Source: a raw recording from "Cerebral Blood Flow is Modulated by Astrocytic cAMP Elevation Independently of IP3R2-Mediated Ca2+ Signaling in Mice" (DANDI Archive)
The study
The authors ask whether raising cAMP in mouse cortical astrocytes changes blood vessel diameter, and whether this needs calcium release through the IP3 receptor type 2 (IP3R2). Astrocytes express bPAC, a bacterial enzyme that makes cAMP under blue light, delivered by AAV.

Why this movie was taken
It is one of many recordings made to compare IP3R2 wild-type and knockout mice; it was not chosen for what it shows. This is an awake wild-type male, 18 weeks old. Somatosensory cortex is seen from above with a one-photon macroscope. Astrocytes carry Pink Flamindo, brighter when cAMP rises; vessels are dark and single cells are not resolved. Left: fluorescence, fixed contrast. Right: smoothed change from the first 18 s (grey none, white brighter, black dimmer; -12% to +12%). Blue light is on from 18.9 to 19.9 s; the even flash then is light leaking into the camera. The clip is an excerpt, 0 to 119.2 s, 150 frames about 0.8 s apart, each averaging 4 raw frames. Motion and bleaching are uncorrected; these and blood volume also alter brightness. Scale not recorded.

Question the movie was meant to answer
Does brightness over the cortex and its vessels change after the blue-light pulse, and if so when, where and in which direction?

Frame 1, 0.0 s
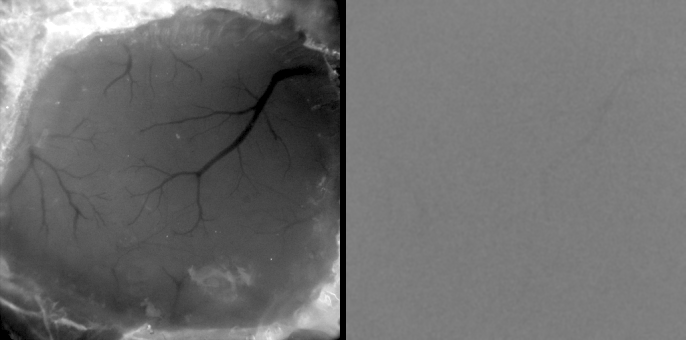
The cortex is at rest before the blue pulse, with astrocyte cAMP and blood volume both near their baseline. The change map is almost uniformly neutral; only a faint darker trace follows the large vessel, probably from slight brain movement or spontaneous fluctuation in vessel calibre in this awake mouse.

Astrocytes fill the tissue between the vessels and wrap them with endfeet, so they can influence the smooth muscle that sets arteriolar diameter. In other work, noradrenaline and other signals acting through Gs-coupled receptors raise their cAMP, which acts through PKA and Epac until phosphodiesterases break it down. Here bPAC will bypass the receptors and make cAMP directly from ATP. The wild-type animal keeps IP3R2, the main route for calcium release from astrocyte stores, so any vascular response could use it.

Pink Flamindo gives the parenchyma a diffuse glow that blends many astrocytes, while haemoglobin absorbs light and makes the branching surface vessels dark. The thick trunk gathering tapered branches may be a draining vein, though flow direction is not visible. Rising cAMP should brighten the tissue, whereas widening vessels or added blood should darken it, so the two responses could oppose each other.

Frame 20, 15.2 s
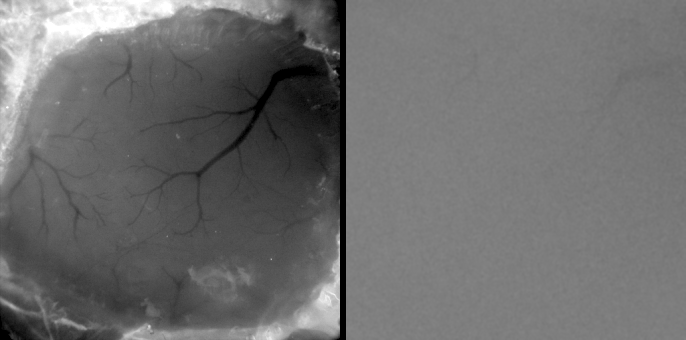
The cortex is still at its pre-stimulus baseline, and by now it has returned close to neutral after a brief spontaneous fluctuation. Around 8 s the large trunk brightened slightly and the tissue where it leaves the window rose by about 2.5%; by 8.8 to 9.6 s its side branch, the left tree and the curved upper vessel were lighter too. At 10.4 s the side branch and upper vessel were still lighter, and by 12.8 s almost all of this had gone. A faint darkening remains along the upper trunk and nearby tissue.

The whole window, bone included, shifted very slightly between 7.2 and 8.8 s, so the awake mouse probably moved. It was back in place by 9.6 s while many vessels were still lighter, so displacement alone does not explain the change; a momentary loss of blood that let more light through fits better. In other work, large draining veins lose haemoglobin within seconds of locomotion onset (PMC11931294), which would suit the trunk if it is such a vein. A widespread astrocyte cAMP rise is less likely, since most of the parenchyma barely changed. Any later bPAC response must outlast or exceed such swings.

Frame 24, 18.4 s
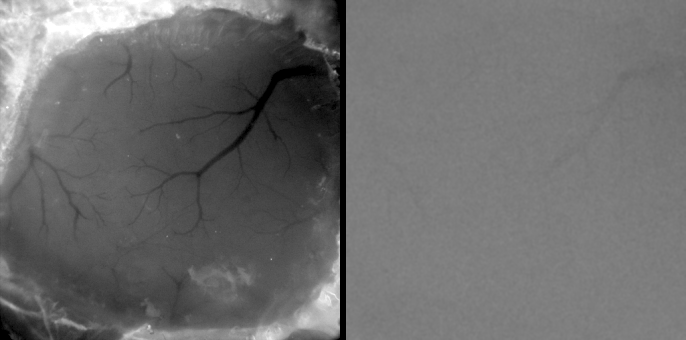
The cortex remains close to baseline just before the blue pulse, but the large vessels appear to be carrying slightly more blood. The faint darkening on the upper trunk spread along its length to the fork by 16.8 s and is still there at 18.4 s, while the smaller vessels show only weak traces that come and go. The tissue beside the trunk's exit also stays about 1% dimmer, but most tissue between vessels is almost neutral, so Pink Flamindo gives no sign of a broad change in astrocyte cAMP.

Extra haemoglobin from a slight rise in vessel filling would absorb more light and darken a vessel this way. Coming several seconds after the vessels brightened, it could be the opposite phase of slow spontaneous vasomotion, or recovery after a bout of arousal; the window stays still here, so a brain shift is less likely. Part of it may be only relative, because the reference average includes that brighter episode. Vessel darkening after the pulse must therefore clearly exceed this existing trace to count as a response.

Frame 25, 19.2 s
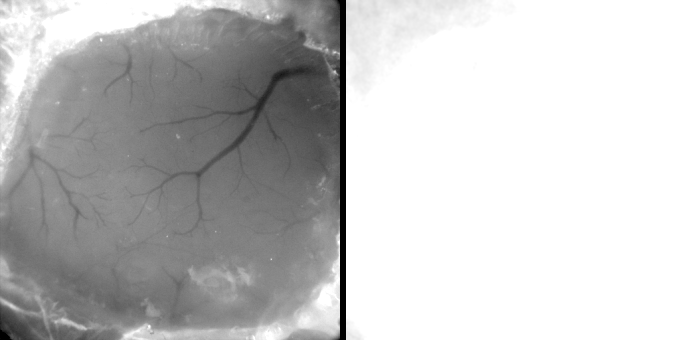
The blue pulse has begun, so bPAC in the astrocytes should now be switching on, but this frame cannot show whether cAMP has risen. The blood-filled vessels brighten along with the parenchyma and the change map saturates almost everywhere, as expected from blue light leaking into the camera rather than from Pink Flamindo. The vessel tree keeps its layout, with no obvious change in calibre, although added light lowers vessel contrast and would hide a small one.

In other work, blue light absorbed by the flavin in bPAC's BLUF domain activates its cyclase; responses in neurons peaked about 1.2 s after a brief flash, and the enzyme's activity decayed in the dark with a time constant near 10 s (PMC8522238). Astrocytes therefore probably begin converting ATP to cAMP now and continue for some seconds after the light goes off. Any cAMP signal or vascular response can be judged only once the leak ends, against the slight vessel darkening already present.

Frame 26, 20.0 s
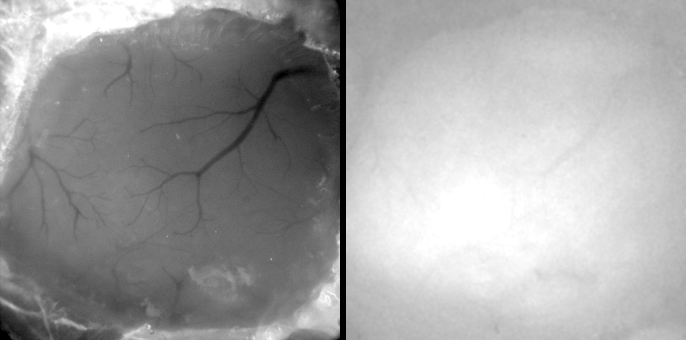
The blue pulse has just ended, and bPAC is probably still making cAMP in the astrocytes, but this frame cannot yet be read as a cAMP rise. Brightness has dropped sharply from the saturated level yet stays above baseline over nearly all the cortex, most strongly in the parenchyma below the left branches of the large vessel and less toward the margins.

The bone around the window is also slightly brighter, and it should contain no responding astrocytes, so leftover leak from the end of the pulse within this averaged frame probably explains much of the glow. An early Pink Flamindo rise could add to it, as could a brief blue-light effect on the mApple-based sensor itself, known from related indicators.

The lower trunk brightens less than the tissue beside it, perhaps continuing its earlier extra blood filling. No vessel clearly changes calibre. A real cAMP signal should persist or grow in the parenchyma while the bone returns to neutral.

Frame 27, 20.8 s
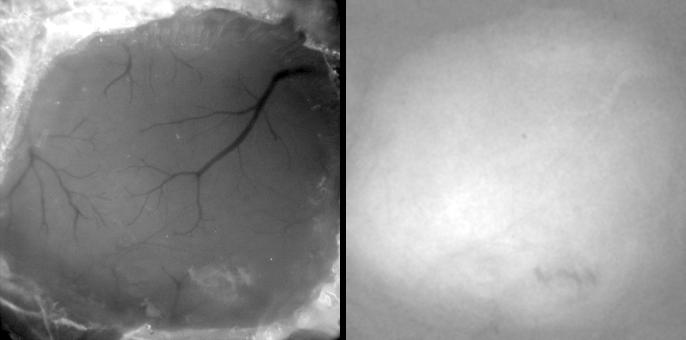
The cortex now shows a brightening that outlasts the blue light, consistent with cAMP already rising in bPAC-expressing astrocytes. The surrounding bone has fallen much closer to neutral, while the parenchyma stays clearly above baseline, most strongly below the left branches of the large vessel. With the pulse ended, direct leak can no longer easily explain this contrast. The gradient probably follows how much blue light reached the tissue, or how densely astrocytes express bPAC and Pink Flamindo.

The tissue is dimmer than at 20.0 s, mainly because the leak has gone. A brief blue-light effect on the sensor's mApple core could still contribute; it should fade, whereas cAMP accumulation should hold or grow.

The lower trunk has lost its darker trace, weakening the earlier idea of sustained extra blood filling, and the upper trunk is faintly brighter than its surroundings. This could be slight blood loss or movement; no vessel clearly changes calibre.

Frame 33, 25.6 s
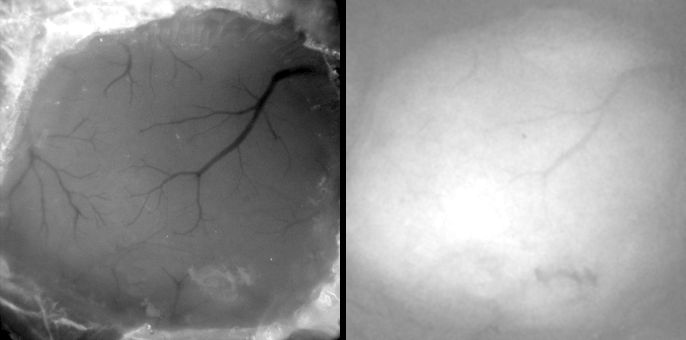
Astrocyte cAMP is probably high and roughly steady more than five seconds after the pulse. Most of the rise was already present by 21.6 s: the strongest area, left of and below the trunk's fork, stood about 12% above baseline then and still does, right at the map's ceiling, while the upper cortex holds near 6%. The upper bone sank to about 1% over the same time, which argues against leftover leak, and a brief blue-light effect on the sensor should also have faded. Such a plateau fits bPAC still making cAMP about as fast as phosphodiesterases remove it.

The vessels meanwhile made their largest darkening so far. The left vessel tree stood out first at 21.6 s, almost all vessels were darker at 22.4 s, and the large trunk remained darkest at 23.2 s, nearly 2% below the tissue beside it, when the left tree had already faded. The tissue dipped slightly as this happened. The window hardly moved, so a brief rise in blood filling, perhaps from arousal, vasomotion or a reaction to the light, is likelier than displacement and could have masked some sensor signal. The trunk is still about 1% less bright than the tissue, but this may simply reflect vessels lacking sensor. No sustained calibre change is clear.

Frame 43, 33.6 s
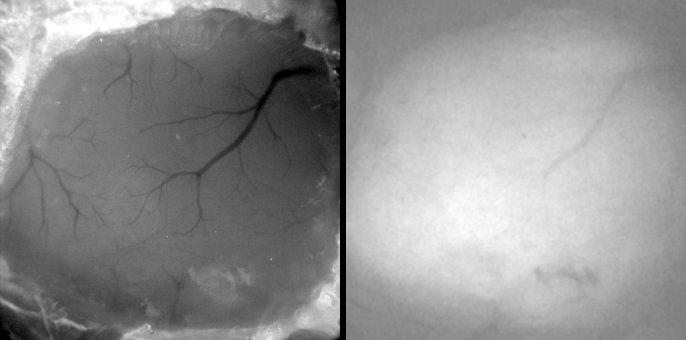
Astrocyte cAMP probably remains near its plateau 14 s after the pulse, with at most the start of a slow fall. The strongest area stood about 12% above baseline at 28.0 s and again at 32.0 s, with small dips between, and is near 11% at 33.6 s; the surrounding parenchyma has slipped slightly too. As bPAC activity decays, phosphodiesterases should begin to remove cAMP faster than it is made. Growing blood volume in unresolved small vessels could also dim the tissue, and bleaching may contribute slightly.

The left vessel tree stood out darker at 27.2 to 28.8 s and faded by 29.6 s, when the large trunk and its branches stood out instead. This repeats the earlier left-then-trunk order while the window stays in place, so recurring vasomotion now seems likelier than brain movement or a single reaction to the light. The lower trunk may be 2 to 3% wider than before the pulse, but the left tree and upper vessel keep their width, so this is too slight and local to call a dilation.

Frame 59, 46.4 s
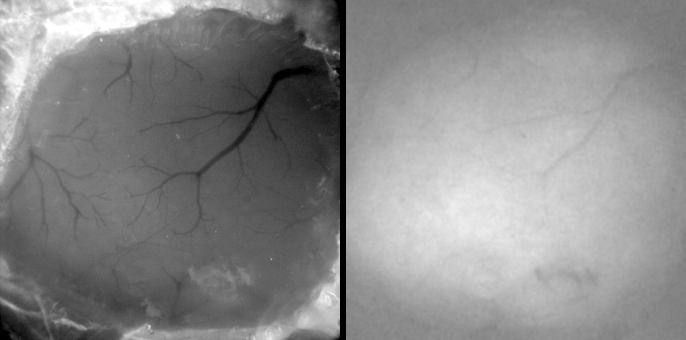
Astrocyte cAMP probably remains raised 26 s after the pulse, but is now falling slowly. The parenchyma recovered slightly around 34 to 36 s and held until about 40 s. It then dimmed, most clearly toward the upper and outer cortex, while the area left of and below the trunk's fork stayed strongest, near 10% above baseline. Phosphodiesterase breakdown outpacing fading bPAC activity would explain the fall, though added blood in unresolved vessels and bleaching could contribute.

The large trunk shows no steady response. A slight shift of the whole window at 36.0 to 36.8 s marks a bout of movement, and the trunk's upper part and side branch became lighter afterwards, at 37.6 s, as if they had briefly lost blood. The trunk was then dark at 40.0 s, nearly invisible at 42.4 s and dark again at 44.0 to 46.4 s. These later swings came without comparable displacement, about four to five seconds apart, within the 0.05 to 0.25 Hz range of vasomotion in awake mice (PMC12361817). A lower branch of the left tree begins to look lighter than the tissue by about 41 s and is slightly narrower than before the pulse, but it fades again at 44.0 s, so a lasting narrowing is not yet clear.

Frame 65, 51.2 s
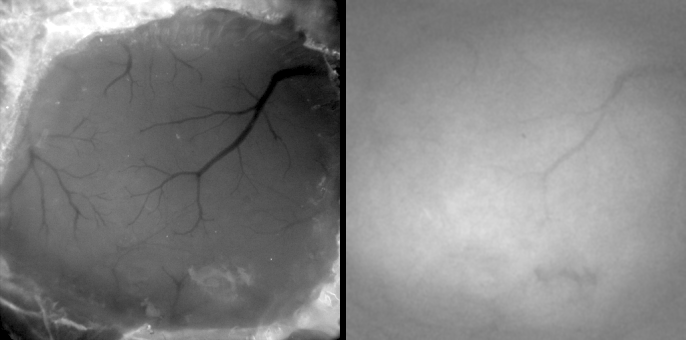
Astrocyte cAMP probably continues its slow fall 31 s after the pulse, while the vessels go through another rapid swing in blood content. The large trunk lost its darker trace by 47.2 s, was brighter than the tissue with its side branch at 48.0 s, then darkened again from 49.6 s, most strongly at 50.4 to 51.2 s.

Small dark marks appeared along the window's edge at 47.2 s, when the whole window, bone included, shifted slightly, so the mouse probably moved. The trunk was lightest just afterwards, with the window back in place, as after the earlier movement near 36 s. A brief loss of blood from a draining vein at the start of movement, followed by refilling, would fit; no change in the trunk's calibre is clear.

The parenchyma held until 48.8 s, then dimmed, especially in the upper cortex and around the trunk's exit; the area left of and below the fork remains strongest. This is faster than the earlier decline and coincides with the trunk darkening. The upper and left bone lost about 1% as well, roughly half of what the tissue lost, so a sizeable part of this step is not astrocytic cAMP breakdown.

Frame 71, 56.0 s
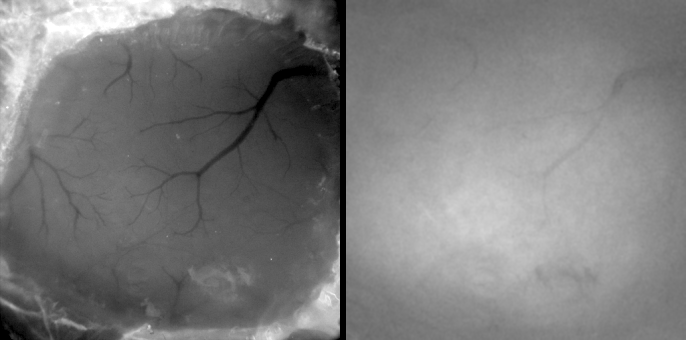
Astrocyte cAMP probably keeps falling 36 s after the pulse, with quick blood-volume swings on top of the slower loss. The parenchyma regained brightness at 52.0 s, just as the large trunk's dark trace weakened, then dimmed again as the trunk darkened by 53.6 s. This reversal supports the earlier view that much of the sharp dimming at 51.2 s was not cAMP breakdown.

By 56.0 s the tissue is nevertheless dimmer than at 51.2 s. The upper and left cortex have lost much of their rise, while a smaller area left of and below the fork stays brightest, near 7% above baseline. Phosphodiesterases outpacing fading bPAC activity would explain this, though the surrounding bone has dimmed by a further 0.5 to 1%, so a shared loss such as bleaching or a change in lighting, and perhaps blood gain, contributes.

A lower branch of the left tree is now brighter than its surroundings in every frame, most clearly at 52.0 s and less so at 54.4 s. The branch is about 6% narrower than before the pulse, while the upper part of the same tree keeps its width and the window is still. Slight local constriction or blood loss is therefore likelier than uneven tissue movement, though the change is small.

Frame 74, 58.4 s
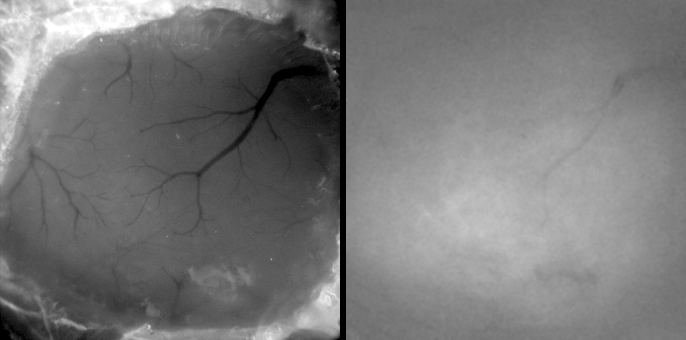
Astrocyte cAMP probably keeps falling 38 s after the pulse, and this step is harder to blame on the large vessels. The parenchyma changed little until 57.6 s, then dimmed by 58.4 s, including the strongest area left of and below the trunk's fork; the upper cortex is now close to baseline. Meanwhile the trunk's side branch and the curved upper vessel lost most of their dark traces, and the trunk's own trace weakened rather than deepened. Dimming without added darkness in these vessels fits phosphodiesterases clearing cAMP as bPAC activity fades, although blood gain in unresolved microvessels or bleaching could contribute, and a vessel stands out less as the tissue around it dims.

The bright streak on the lower branch of the left tree holds almost the same strength from 56.0 to 58.4 s, and the window does not move. This steadiness supports the slight local narrowing suggested at 56.0 s. The other measured vessels show no comparable change in calibre.

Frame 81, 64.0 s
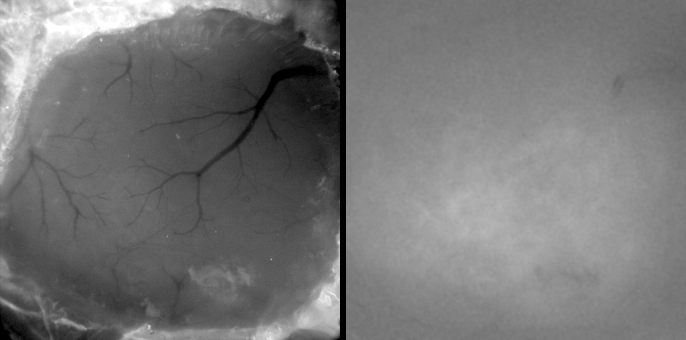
Astrocyte cAMP probably keeps falling 44 s after the pulse. The parenchyma brightened slightly at 59.2 s, as the large trunk's dark trace nearly vanished, then dimmed unevenly while the trunk darkened again from 60.0 s to a maximum near 61.6 to 62.4 s. By 64.0 s the trace had almost gone once more, leaving only a patch at the bend, yet the tissue did not recover. Since the trunk looks similar at 59.2 and 64.0 s, the dimmer tissue at 64.0 s is hard to blame on that vessel and fits phosphodiesterases outpacing bPAC as its activity decays.

The area left of and below the fork remains brightest, about 4 to 5% above baseline. The uppermost cortex is now slightly below baseline; cAMP simply returning to rest would not carry it below, and the surrounding bone has fallen about as far, so bleaching or a change in lighting probably contributes there. The window stays still through the trunk's quick reversals, so these look like vasomotion rather than movement. The trunk shows no sustained calibre change, and the left tree's lower branch stays slightly narrowed.

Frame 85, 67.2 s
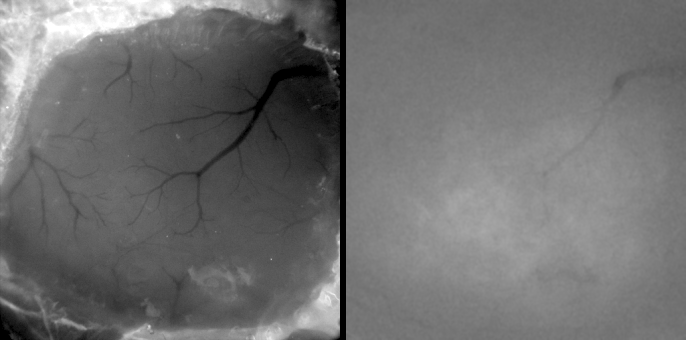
Astrocyte cAMP probably continues its slow decline 47 s after the pulse, but another vascular swing obscures how much of this step is sensor signal. The parenchyma held at 64.8 s, then dimmed as the large trunk darkened again: a thin trace ran from the bend to the fork at 65.6 s, reached the branch below by 66.4 s, and deepened toward the trunk's exit at 67.2 s. The two changes overlap and the window does not shift, so added haemoglobin could account for part of the loss, alongside phosphodiesterase breakdown of cAMP.

The area left of and below the fork still holds the most signal, but only modestly above baseline. The uppermost cortex and its margin now look slightly below baseline, which strengthens the case for bleaching or another non-astrocytic loss. The streak on the left tree's lower branch was present throughout, strongest at 66.4 s, so the local narrowing there persists beneath small fluctuations. No sustained calibre change is clear in the trunk.

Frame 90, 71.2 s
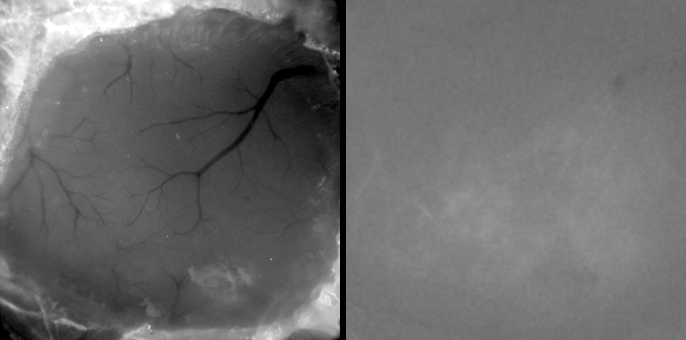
Astrocyte cAMP probably keeps falling 51 s after the pulse, and much of this loss comes while the surface vessels look lighter, not darker. The parenchyma changed little to 68.0 s, slipped slightly, then dimmed more clearly by 71.2 s, leaving a weak rise left of and below the fork. Meanwhile the large trunk's dark trace faded from 68.8 s and by 70.4 s survived only as a patch at the bend. Added blood in the trunk therefore cannot easily explain the dimming, which fits phosphodiesterases outpacing decaying bPAC, though microvessel blood and bleaching remain possible.

The left tree brightened along several branches at 68.8 to 69.6 s, then faded except on its lower branch. With no paired dark edges and no shift of the window, brief blood loss or constriction is the likelier cause. The dark arc around the pale patch near the lower window edge weakened too, but it probably just contains little sensor and so stands out less as the tissue around it returns to baseline. Apart from the slightly narrowed lower branch, no sustained calibre change is clear.

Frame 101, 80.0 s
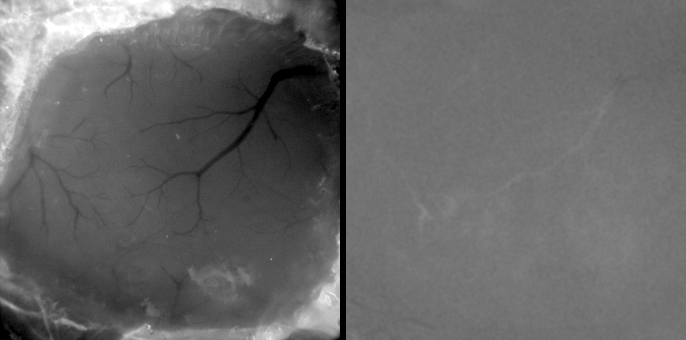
Astrocyte cAMP is probably close to its resting level 60 s after the pulse. The parenchyma lost almost all of its remaining rise, leaving weak patches left of the trunk's fork and in the lower right cortex that stand only about 1% above the upper cortex and no longer above the original baseline. Phosphodiesterase breakdown as bPAC shuts off fits this tail. The upper cortex and the surrounding bone both sit 1 to 1.5% below baseline, so bleaching or a change in lighting shifts the endpoint for the whole field.

The vessels briefly lightened together at 72.0 to 72.8 s: the large trunk, its side branch and other branches brightened, the tissue rose slightly by 72.8 s, and the vessels had reversed by 74.4 s. The window did not move, so a short loss of blood is likelier than displacement.

At 80.0 s the trunk is lighter again from below its bend past the fork, along with the left tree's lower branch. The tissue did not recover, so this is not renewed cAMP. The line is narrower than the trunk, so a small change in its filling or width is possible, but only persistence would favour constriction. The lower branch does persist: it has stayed lighter throughout and is about 8% narrower than before the pulse.

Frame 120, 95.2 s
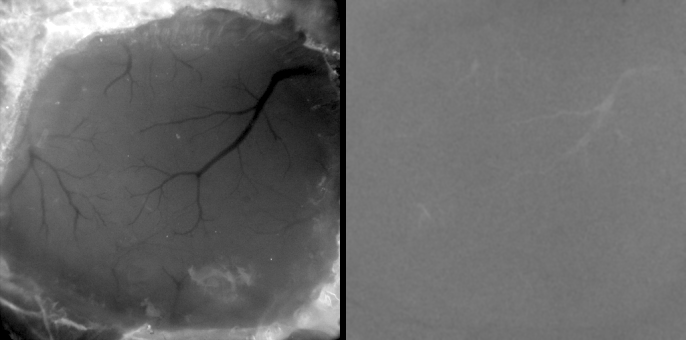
Astrocyte cAMP is probably back near rest by about 88 s, when the last weak rises in the parenchyma have almost gone, and the main event is now vascular. The lightening of the trunk at 80.0 s did not persist: it was gone by 82.4 s and partly back at 84.8 s, so it gives no support for sustained constriction of the trunk.

A larger episode began by 90.4 s at the trunk's exit, and by 92.8 s the trunk, its branches, the upper vessels and part of the left tree were all lighter. By 95.2 s only the trunk, its side branch and a few traces remained. The whole window shifted slightly back and forth from 90.4 to 93.6 s, with new dark marks at its edge, so the mouse was probably moving. The window was back in place by 94.4 s while the trunk was still clearly lighter, and the trunk brightened across its width, which fits a brief loss of blood during a bout of movement, as reported for large draining veins in other work (PMC11931294). Upstream constriction could do the same.

The similar start at the trunk's exit around 8 s, before the pulse and also with movement, favours a spontaneous event over a delayed bPAC response. The left tree's lower branch stays lighter and narrower throughout.

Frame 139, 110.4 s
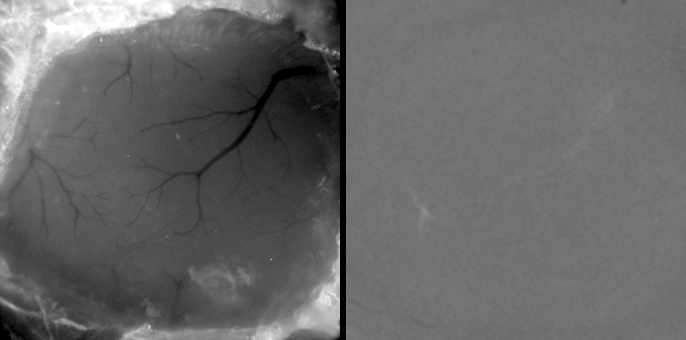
Astrocyte cAMP has probably settled at rest, and most vessels have recovered from the spontaneous episode. The parenchyma is uniform and slightly dimmer than at 95.2 s, and the bone dims with it. With no patch of raised signal left, this slow drift more likely reflects bleaching or lighting than further cAMP breakdown.

The large trunk lost its lightening within about 2 s, and by 97.6 s its exit and the curved upper vessel were faintly darker than the tissue. With the window still, brief refilling is the likelier cause, repeating the lighter-then-darker order seen before the pulse. After that, mostly weak traces came and went, along with a slightly stronger lightening of the trunk at 103.2 to 104.0 s and a faint light patch where the side branch joins.

The left tree's lower branch behaves differently: its bright streak is present throughout and is longer at 110.4 s. The branch is now 8 to 9% narrower than before the pulse and less dark, while the upper part of the same tree keeps its width. This points to lasting local narrowing or blood loss, although a slight local change of focus could mimic it. The change built up slowly while astrocyte cAMP was still raised and has outlasted it, in one branch only, so it is weak evidence for a bPAC-driven constriction.

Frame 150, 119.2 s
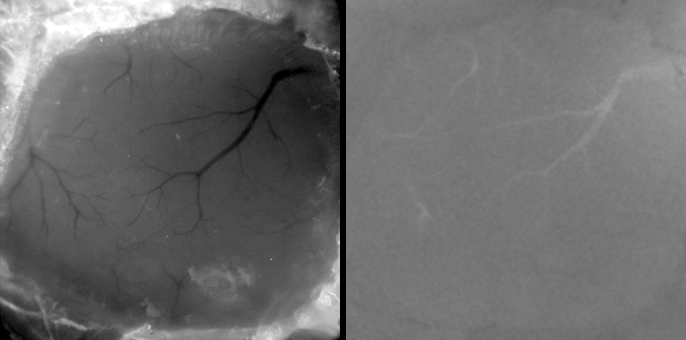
The cortex ends the clip in another fast vascular episode, with no sign of a new astrocyte cAMP rise. The trunk and side branch lightened at 113.6 s and had reversed by 115.2 s, when a thin dark line lay beside a light one along the upper trunk. The window did not shift then, so this may be the vessel's core refilling before its edge, or a very local displacement. Within a further 0.8 s the trunk and left tree lightened. By 117.6 s most surface vessels had joined; at 119.2 s the left tree has largely faded while the trunk, side branch and curved upper vessel remain lighter.

The window shifted briefly only at 117.6 s, with brightening of tissue and margin at the trunk's exit, so movement accompanies the episode. The lightening had already begun by 116.0 s and spans the trunk's width, which fits brief blood loss more than displacement. The resemblance to the episodes near 8 and 90 s favours spontaneous activity over a delayed bPAC effect.

The left tree's lower-branch streak persists, though shorter, and the branch remains about 9% narrower than before the pulse. Overall, the clip supports a transient astrocyte cAMP rise and no sustained change in the trunk's calibre, but one small branch narrowed slowly for a reason that this recording cannot settle.

